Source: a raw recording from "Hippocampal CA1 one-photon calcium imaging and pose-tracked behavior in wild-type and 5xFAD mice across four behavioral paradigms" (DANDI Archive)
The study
An open collection of miniscope recordings from dorsal CA1 of freely moving mice in three kinds of open field and a contextual fear task, made for asking how CA1 cells represent place, movement, objects and context across days, genotypes and treatments.

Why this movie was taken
It is one recording of many, not chosen for its content. A 12-month-old male 5xFAD (amyloid model of Alzheimer's disease) mouse explores a round 98 cm arena on day 1 of 3, with no injection that day. Neurons express GCaMP6s (brighter when calcium rises), imaged through a GRIN lens. Left: fluorescence at fixed contrast. Right: local rise above each pixel's baseline, black 0 to white +62%, diffuse background removed, so field-wide changes show only on the left. The 59.43 s clip starts 253 s into the session; 178 frames, each averaging 10 (about 0.34 s), so faster events are blurred. Pixels 2.47 µm. Motion-corrected by the authors; lossy compression leaves blocky texture. Scored behaviour: speed mostly 5-21 cm/s in 0-20 s, about 1 in 20-30 s, then variable, 2-22; centre zone 13.4-14.5 s; rearing 44.5-45.1 s.

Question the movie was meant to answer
Which CA1 cells change in calcium, when and where in the field, and does this relate to the mouse's movement or position?

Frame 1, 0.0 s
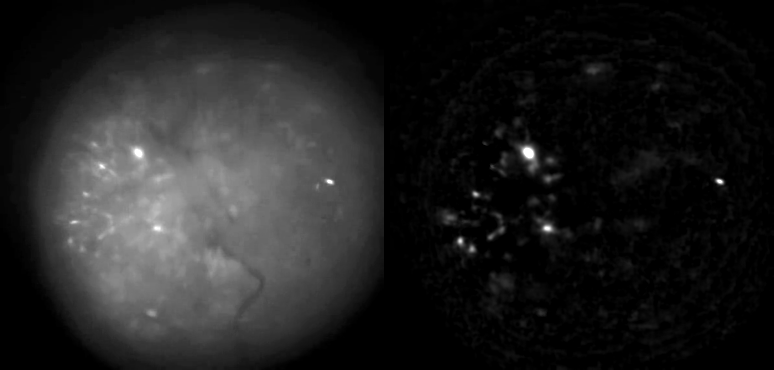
Dorsal CA1 of a 12-month-old 5xFAD mouse is sparsely active as the animal moves slowly along the arena wall. From other work, CA1 pyramidal cells integrate entorhinal and CA3 input on their dendrites, and local interneurons restrain them. Many fire bursts only when the animal crosses a particular place, so at any moment a small subset is active. Each burst opens voltage-gated calcium channels. GCaMP6s binds the calcium that enters and stays bright for a second or more after spiking stops. The CAG promoter is not specific to pyramidal cells, so interneurons may be labelled too. Amyloid has been linked to a mix of hyperactive and silent neurons in mouse models [PMC12415221] and to less stable place tuning in young 5xFAD mice [PMC13558906]; one animal cannot test that here.

One compact cell is far above its own baseline, probably a soma that has just burst. A smaller one below it and an isolated one across the field are also raised, while most of the field sits near baseline. Around the brightest cell, short curved segments and beads are also elevated; these are probably dendrites or axons near the focal plane, though several could belong to one neuron. A dark, winding blood vessel, where haemoglobin absorbs light, crosses the tissue. The diffuse glow mixes out-of-focus neuropil with resting indicator, so its level alone cannot be read as activity. Whether these cells follow place or speed needs later frames.

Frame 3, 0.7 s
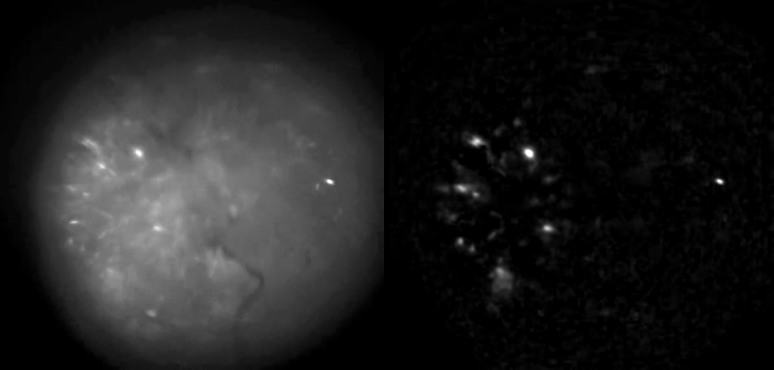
Activity is passing from one small group of CA1 elements to another while the animal runs. The brightest cell and the one below it are dimming, and the curved segments between the active spots fade with them. This gradual fall suggests that spiking has slowed or stopped, leaving membrane pumps, exchangers and ER uptake to clear calcium as GCaMP6s slowly releases it.

Two new sites on the same side of the field rise much faster, mostly within the last third of a second, which fits fresh bursts opening calcium channels. The upper one brightens together with a thin, curved process leading from it, so the two probably belong to one neuron, with calcium entering its dendrite as well. A broad, soft-edged patch farther down climbs more steadily, probably a cell or neurites below focus. The isolated cell across the field barely changes. This staggered turnover argues against one shared signal driving all of them, but cannot yet separate place from speed.

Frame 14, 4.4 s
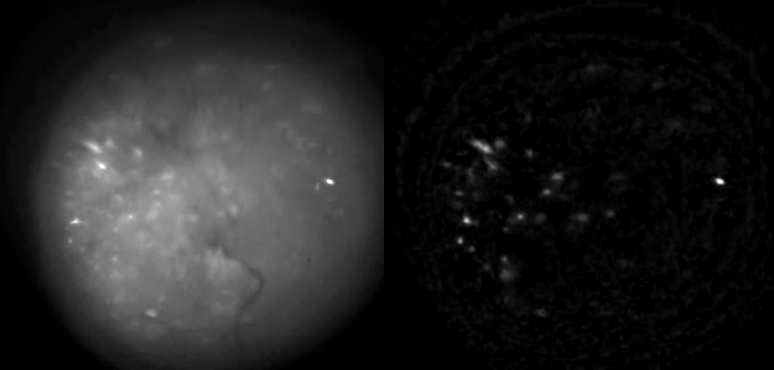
CA1 activity keeps handing over from one small group to the next as the mouse speeds up along the wall, and each burst leaves a slow calcium tail. The cell that was brightest fades smoothly to near baseline over more than three seconds, with no sign of a second burst; the one below it fades too.

Meanwhile, a branched set of neurites near the edge peaks at about 1.3 s, two neighbouring spots at 2.0 s and another spot at 3.7 s. The pair brightens together from about 1.7 s, but the lower spot fades sooner, so two co-active cells are a little more likely than two parts of one neuron. By 4.4 s, elongated processes higher up are brightening, and several weaker sites toward the middle of the field have joined.

The isolated cell across the field dims until about 1.7 s and then recovers, probably through renewed spiking. The mouse averages about 5 cm/s in the first two seconds and 13 cm/s in the next two, so this recovery would also fit a response to speed. The succession elsewhere would suit cells with different place fields, but the exact path along the wall is not given, so speed or internally generated sequences remain possible.

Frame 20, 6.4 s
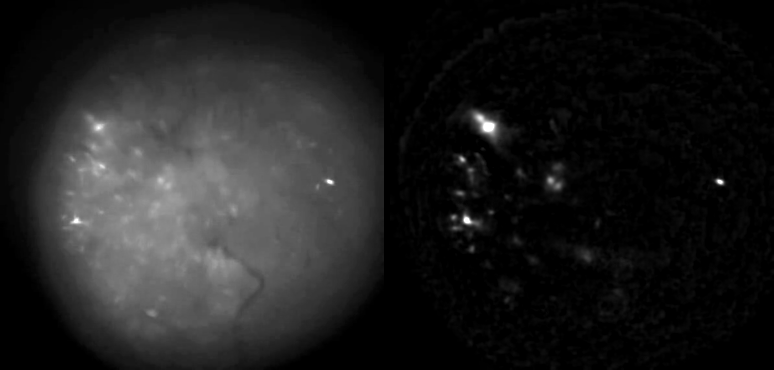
A CA1 neuron near the edge of the active side starts the strongest burst since the first cell, as the group active at 4.4 s falls away. It is at baseline until 5.4 s, rises steeply by 5.7 s, passes the top of the display range by 6.0 s and stays there at 6.4 s. A rise from baseline to saturation in about 0.6 s that then holds suggests a fast burst followed by further spiking. An elongated extension beside it brightens more weakly and slightly later, probably a proximal dendrite of the same cell; the surrounding halo is at least partly scattered light.

A second site, below it along the edge, dims after 4.4 s, then jumps between 5.7 and 6.0 s together with a short side process: a renewed burst within seconds. The elongated processes nearby fade by 5.4 s, and a more central spot peaks near 5.0 s and fades. A close central pair emerges by 5.7 s and is still raised at 6.4 s. The isolated cell stays raised, so some cells sustain activity while others hand over.

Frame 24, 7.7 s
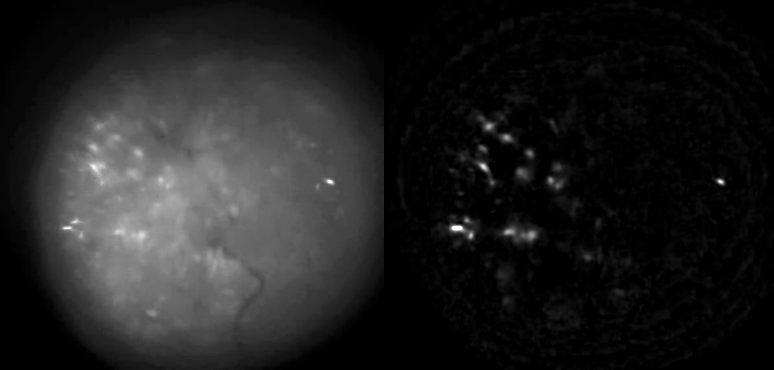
CA1 activity turns over again while the mouse is still running by the wall, and more sites are now active at once. The strongly bursting edge cell has stopped or slowed its spiking: its compact core stays above display range until 7.1 s and then dims, while its extension already weakens from 6.7 s. An earlier fall in a thin process fits a dendrite that clears calcium faster than the soma, so the reading of one neuron still holds but is not proven.

As the recently active lower edge site fades, an elongated element right beside it jumps at 6.7 s and exceeds display range by 7.1 s, with a smaller spot below it. Their opposite courses mean these are probably different cells. Between the two edge groups, a curved process and a bead at its end light up together at 7.1 s, as expected if one neurite fills with calcium.

Further inward, new sites join at 7.4 and 7.7 s, including a row whose parts start separately, so probably several cells. The central pair is weakening but still raised, and the isolated cell persists. At about 15 cm/s the mouse could cover some 20 cm of wall in this interval, enough to enter new place fields, but its exact path is not given.

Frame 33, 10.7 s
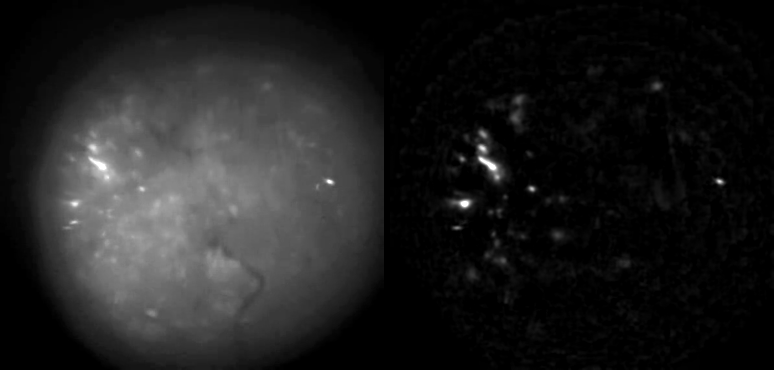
CA1 passes through a spell of many weaker responses, then two strong bursts begin within about half a second of each other. The lower edge element fades steadily from about 8.5 s, probably calcium clearance after its burst. A short process above it brightens at 8.1 s and has largely faded by 9.4 s. The central pair is close to baseline by 8.7 s.

Next, a soft-edged spot with a chain of beads below it builds from 8.7 to 9.4 s, then declines; these could be one neuron's neurites or several small sources. Between 10.1 and 10.7 s, a thick process near the upper edge and a compact edge cell both jump past display range, as expected from rapid calcium entry during bursts. The process overlaps the neurite lit at 7.1 s, so it may be the same neuron firing again.

A weak spot also emerges on the inner side of the active region by 9.4 s, while the isolated cell stays raised. Because the mouse is running by the wall throughout, running alone does not explain which cells fire.

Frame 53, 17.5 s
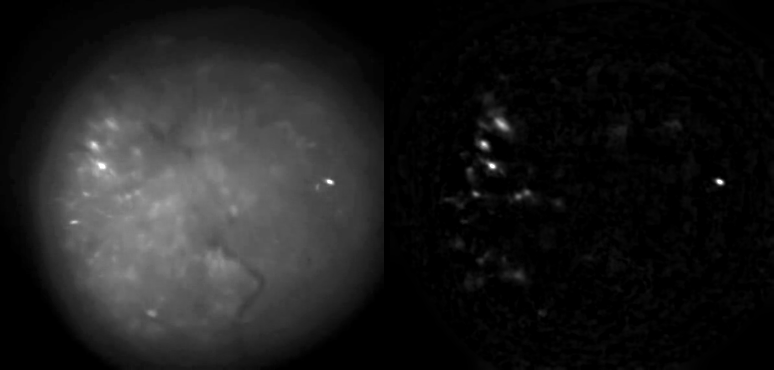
CA1 now holds activity at two neighbouring sites instead of passing it on quickly. The thick upper process starts at 10.7 s and the spot just above it follows by 11.4 s, around the time the mouse leaves the wall (11.0 s). Both exceed display range by 11.8 s and are still there at 16.5 s, longer than a single burst's calcium tail would usually last. Their bright areas shrink by 15.1 s, rebound at 15.8-16.1 s and fall by 17.5 s, so renewed spiking probably tops up calcium in both. This shared course suggests co-active cells, or parts of one neuron. As the glare falls, the thick process resolves into a compact core with a tapering extension, probably soma and dendrite.

The mouse stays off the wall from 11.0 to 16.1 s, which the pair's sustained activity matches closely. That would fit cells favouring the inner arena, although one excursion cannot establish spatial tuning.

Other sites keep turning over. The lower edge group gains members by 13.1 s, then collapses by 14.1 s as a beaded chain lights beyond the extension; that chain largely fades by 15.1 s. These changes bracket the centre-zone visit (13.4-14.5 s). By 17.5 s a third, higher site has brightened while the pair declines. The isolated cell remains raised.

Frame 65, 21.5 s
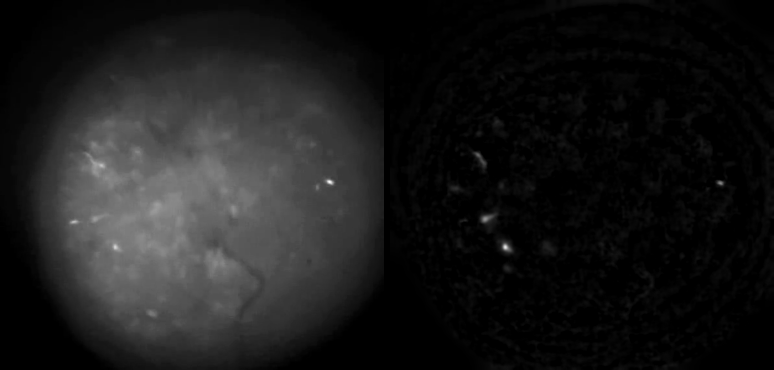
CA1 quietens as the mouse slows to near stillness at about 20 s, but a few cells still burst. The three upper sites fade by 20.1 s, the middle one after a small rebound at 18.8 s, as expected when spiking lapses and calcium is cleared. The diffuse glow of the whole field falls too, from its level during the run to about 17% lower by 21.5 s. Compact, steady landmarks keep their contrast, so this is not simply a dimmer lamp; less activity in neuropil and out-of-focus cells would explain it, but blood flow also changes with running in other work [PMC7713412], so it is not a pure calcium signal.

Softer, probably deeper sources peak briefly at 19.5-20.1 s. By 20.1 s a thin, forked process has lit up where the pair sat, and it fades over the next second or so. It outlasts the adjacent core, so it may belong to another neuron, although a local dendritic signal is possible. Two lower sites then jump together by 20.5 s and remain raised at 21.5 s, after the mouse has slowed.

The isolated cell, raised throughout the run, dims with the slowing, which hints at a link to movement. In other work, sharp-wave ripples recruit CA1 cells at rest; these bursts could be ripple-related or reflect where the mouse stopped, and neither is measured here.

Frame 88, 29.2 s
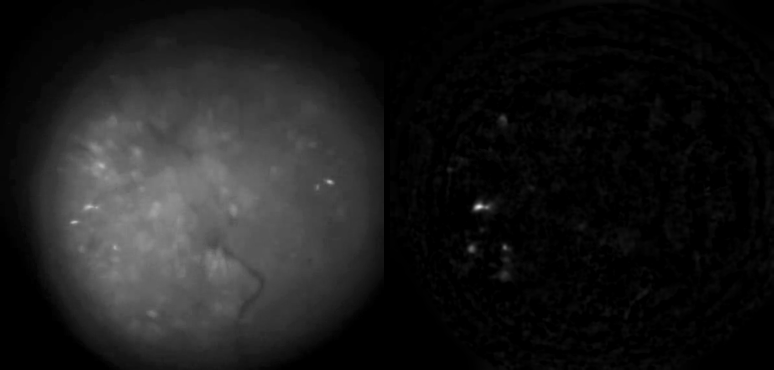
While the mouse stays almost still by the wall, CA1 activity becomes sparser and splits into repeated and brief responses. The lower compact cell stays active: it rises again slightly at 21.8 s, falls until 23.8 s, jumps past display range at 24.2 s, holds there for over two seconds and fades to a weak spot by 29.2 s. One calcium tail would not rise again, so it probably fired several bursts, as a place cell might if the mouse stopped in its field.

At 22.8 s several sites light up together, including an edge element and two spots further inward, and most are nearly gone by 24.2 s. This brief co-activation could be ripple-related, but frame averaging hides such fast timing. A triangular upper cell, probably a soma, appears abruptly at 24.8 s and decays over more than four seconds, which is long for a single tail, so some further spiking is likely. By 29.2 s another elongated element has brightened with weaker spots below it.

The isolated cell keeps dimming through the whole still period: its excess over its surroundings falls to roughly two thirds of the running level by 22.8 s and to about half by 29.2 s, although the baseline-corrected view already shows almost nothing at 22.8 s. That decline is far slower than one GCaMP6s tail, so its firing probably wanes gradually with immobility; a location it favours remains possible.

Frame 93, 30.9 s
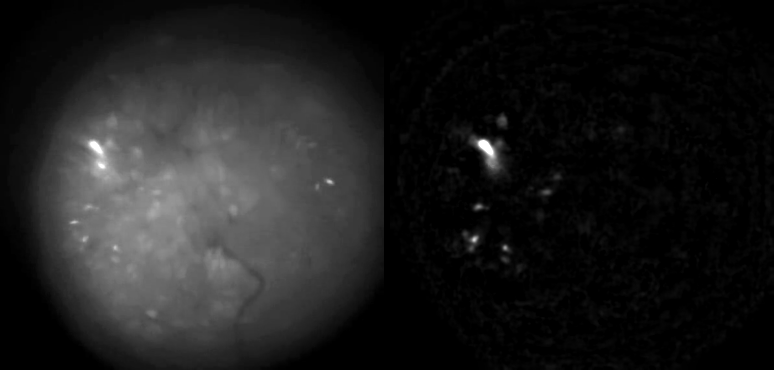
A CA1 neuron begins a strong burst around the end of the still period. It sits at the place of the upper member of the pair that was active while the mouse was off the wall at 11-16 s, so it is probably the same cell. It is at baseline at 29.9 s, exceeds display range by 30.2 s and is larger still at 30.9 s, so spiking probably continues and adds calcium faster than it is cleared. Its core and tapering extension rise together, probably soma and proximal dendrite. The site of the pair's lower member, just beyond the extension's tip, stays low until 30.6 s and brightens only by 30.9 s, suggesting a neighbouring cell recruited later; the brief dark hole there is probably from background removal.

The elongated element fades, as calcium clearance predicts. Two lower spots step up together at 29.9 s, then weaken, and a neighbour of one brightens at 30.9 s as two faint inner spots appear.

The mouse starts moving again at about 30 s and is scored as leaving the wall at 30.9 s, so movement or an approach to the inner arena could drive this shift; the diffuse glow also begins to recover. The isolated cell shows nothing above its baseline threshold, but its raw brightness stops falling and starts to climb, by about a quarter between 29.2 and 30.9 s.

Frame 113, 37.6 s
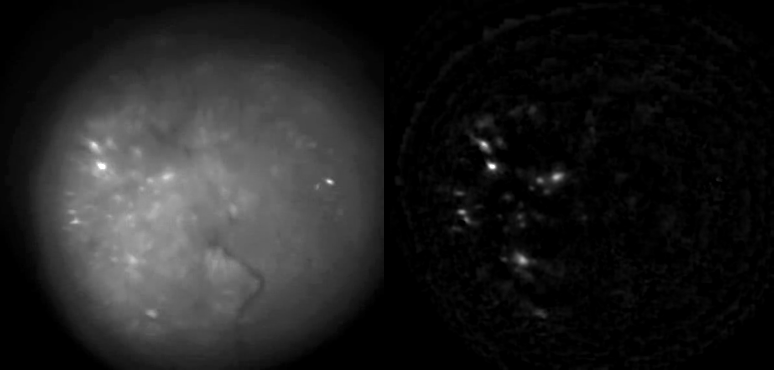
CA1 activity spreads across more cells after the still period, then returns to two that were active at its end. By 31.9 s the strongly bursting cell is past its peak, the spot beyond its extension stands out separately, and about ten weaker sites are raised lower along the edge and inward. Most then fade as a broad patch with brighter beads flares beside the burst cell at 33.2 s. This is probably an out-of-focus neuron with overlapping neurites. It largely collapses by 34.2 s, faster than most tails here, while fixed landmarks keep their contrast, so a large focus shift is unlikely.

An upper spot peaks at 33.9-34.2 s, and a compact lower edge site lasts until 35.3 s. At 35.6 s the burst cell and its lower neighbour jump together again, which calcium clearance alone cannot produce. The first then fades more, supporting two separate, co-active cells. The mouse is off the wall for nearly all of this time (30.9-37.2 s), as it was when this pair was last sustained. By 37.6 s a central pair and a softer lower site have joined.

The isolated cell stays close to its baseline threshold, but speed is low too, averaging about 6, 6 and then 2 cm/s. Its raw brightness rises, sinks again by 35.3 s and climbs once more as speed reaches about 13 cm/s at 36-38 s. That favours a graded link to speed.

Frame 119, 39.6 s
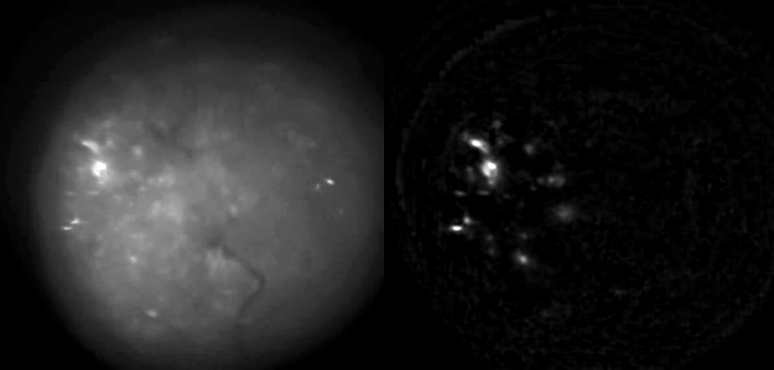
CA1 shifts from two strong sites to a brief, shared response across many cells, then to a strong burst at the upper sites. By 37.9 s a lower edge cell jumps past display range while the central pair broadens and an inner cluster and several edge sites brighten. This is much the same arrangement as at 7.1-7.7 s: the same elongated edge element with its close neighbours, the same forked neurite near the upper sites and the same central cluster. The mouse was moving by the wall then, and has just returned to the wall (37.2 s) now. A set of cells that recurs in this way suggests shared place or context drive; a ripple is less likely in a mouse averaging about 13 cm/s. The diffuse glow rises too, consistent with neuropil activity.

Most of these sites fade over the next second or so, as calcium is cleared, while the edge cell stays bright longer, probably through continued spiking. A beaded, curved process below the lower member of the upper pair becomes visible, probably a neurite.

That member starts rising at 39.3 s and by 39.6 s exceeds display range together with an elongated element above it. This element lies about 20 µm from the upper member seen earlier, so it is probably a different cell or neurite, and this is not a clear repeat of the pair. A soft, probably deeper source also emerges centrally. The isolated cell's small rise at 37-38 s ends as the mouse slows to about 4 cm/s.

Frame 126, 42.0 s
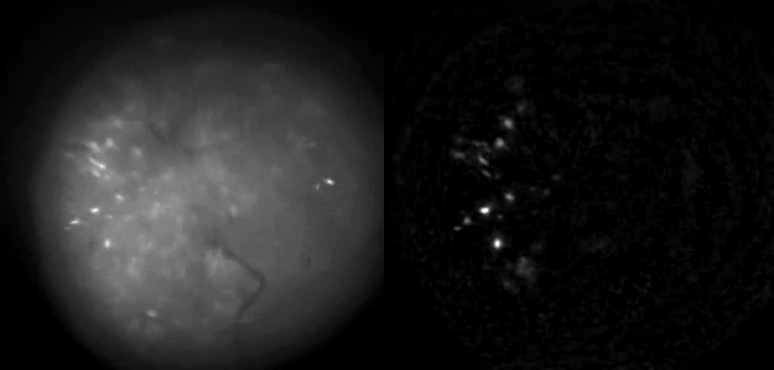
CA1 activity switches back from a shared response to a succession of bursts, each in a different cell. The strong upper burst ends quickly: its lower member loses almost half of its signal by 40.3 s. What remains there resolves into thin, nearly parallel strands, so overlapping neurites probably contribute to the activity at this site.

By 40.0 s the small spot beside the lower edge cell jumps past display range, together with an oblique process that is probably its neurite, and two inner cells brighten. These fade as a mid-field cell joins by 41.0 s, its edge-side neighbour by 41.6 s and a compact cell below by 42.0 s. Abrupt, staggered onsets with slower declines fit separate bursts better than one common input. The later ones come after the mouse leaves the wall again (40.7 s), so they could reflect successive place fields; an internally generated sequence is not excluded, because the exact path is not given. The isolated cell gives only a slight lift at about 41.3 s, while the mouse averages about 8 cm/s.

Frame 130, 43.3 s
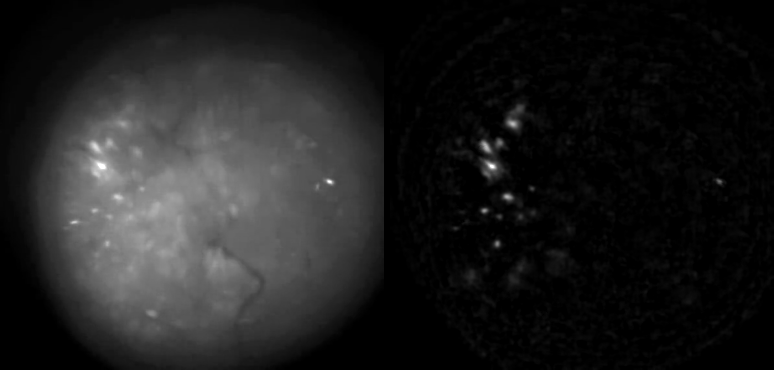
CA1 activity moves from the lower edge cells back to the upper group, and the isolated cell across the field becomes clearly active again after some 20 s near its baseline threshold. The edge-side cell and the compact cell below it dim steadily, as expected when bursts have ended and calcium is being cleared. Meanwhile an upper cell climbs through 42.6 s and peaks near 43.0 s, and the mid-field cell strengthens rather than decaying, so it probably fired again.

Between 43.0 and 43.3 s both members of the upper pair jump together, the lower after a faint build-up around its strands. This repeats their co-activation while the mouse is off the wall, again fitting shared input or overlapping neurites. The smooth decline of the lower cells argues against a field-wide focus shift.

The isolated cell is weak at 43.0 s and clear at 43.3 s. Its return coincides with a change from slow, halting movement to a real run: the mouse averages about 13 cm/s at 42-44 s, after only 2-8 cm/s for most of the previous 22 s. A link to running speed explains both its silence and its return, although a preferred place could still add to it. Sustained, speed-following calcium is common among CA1 parvalbumin and somatostatin interneurons [PMC10808551], so this cell could be an interneuron.

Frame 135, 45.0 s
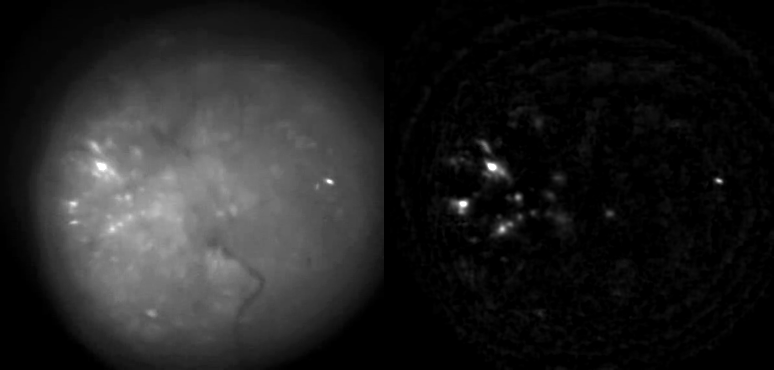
CA1 hands activity to new cells around the time the mouse rears (scored 44.5-45.1 s), but only some of this turnover can follow the rear. An edge cell is near baseline at 43.6 s, appears at 44.0 s and exceeds display range by 44.3 s, before the rear begins. It stays there with a dimmer part just below, so it probably keeps spiking.

Meanwhile the highest upper cell fades, as calcium clearance predicts. The upper pair diverges: the upper member dims to a thin process, while the lower one dips slightly, then strengthens from 44.7 s along a tapering extension, probably its dendrite. This supports two separate cells. As the mid-field cell fades, its immediate neighbour brightens at 44.7 s, and a lower cluster jumps at 45.0 s.

These later onsets fall within the rear and could reflect posture, but place or a small focus shift remains possible. The isolated cell strengthens until about 44.0 s and stays raised, so its return also precedes the rear.

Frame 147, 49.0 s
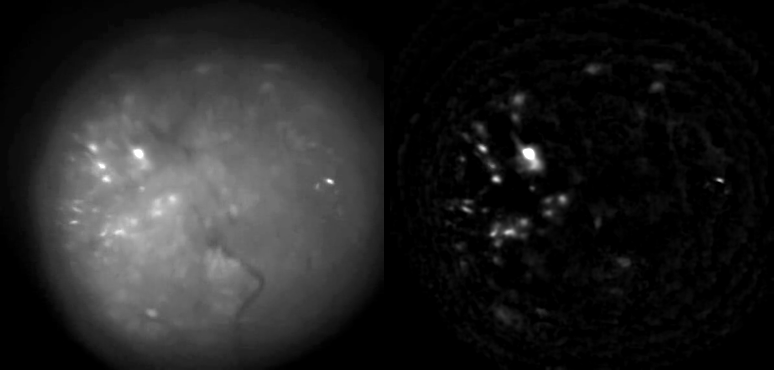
CA1 activity spreads around the end of the rear into many smaller responses, then one cell bursts strongly. The edge cell declines smoothly from 44.7 s and has lost most of its signal by 46.0 s, while beads, thin processes and a soft mid-field arc emerge from 45.3 s and the diffuse glow rises. Fixed landmarks keep their contrast, and most of the new sites last a second or more and fade gradually, so a shared input recruiting a new set of cells explains this better than a focus shift. The mouse reaches the wall at 46.1 s, running at roughly 20 cm/s, so a change of place or speed could be that input.

By 46.0 s a compact spot stands out just below the lower member of the upper pair, on its supposed dendrite, and outlasts it; that extension may therefore belong partly to a second neuron. Both dim by 49.0 s, as calcium clearance predicts, and a site below peaks at 47.0 s and fades.

Between 48.3 and 49.0 s a cell further inward jumps from near baseline past display range with a thin process, probably its dendrite, while a lower cluster re-brightens. It is at the place of the cell that was brightest at the very start of the clip, so probably the same neuron bursting again. The isolated cell's rise weakens by 48.3 s. These onsets follow the rear by over three seconds, so posture is an unlikely direct trigger.

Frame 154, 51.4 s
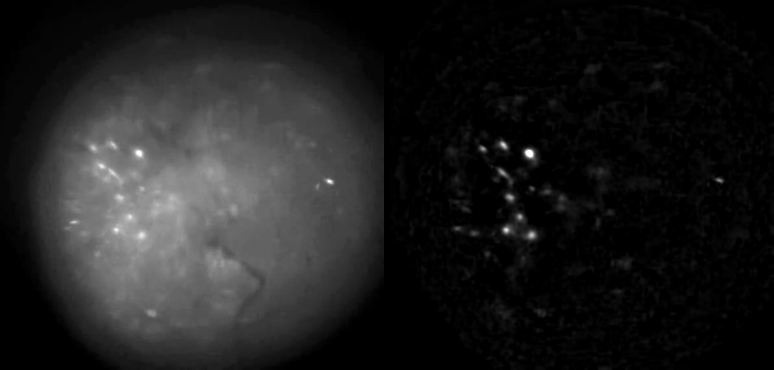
CA1 passes activity from one strongly bursting cell to several smaller neighbours in turn. The inner cell stays above display range at 49.7 s, then shrinks slowly while its thin process and lower halo fade by about 50.7 s. The core outlasting both fits decaying calcium in a soma, perhaps with some continued spiking, and slender neurites that clear faster because of their larger surface relative to volume.

A neighbour on its edge side, absent at 49.0 s, appears at 49.4 s, peaks by about 49.7-50.4 s and then declines, as expected for a separate cell's burst. The lower cluster meanwhile changes membership: its elongated elements fade as a compact spot brightens from 50.7 s, and by 51.4 s three discrete spots remain, probably different cells. Between these groups, an oblique process lights at 51.0 s, with a spot below it strengthening by 51.4 s.

These staggered onsets, seen while other sites decay smoothly, argue against a simple focus shift. The isolated cell stays weakly raised. The mouse is back by the wall from 49.6 s, and several of the sites now active, including the inner cell and parts of the lower row, were also active together near 9.4-9.7 s, when it was last running by the wall before heading inward. That would fit place-related firing, but which part of the wall it visited is not given.

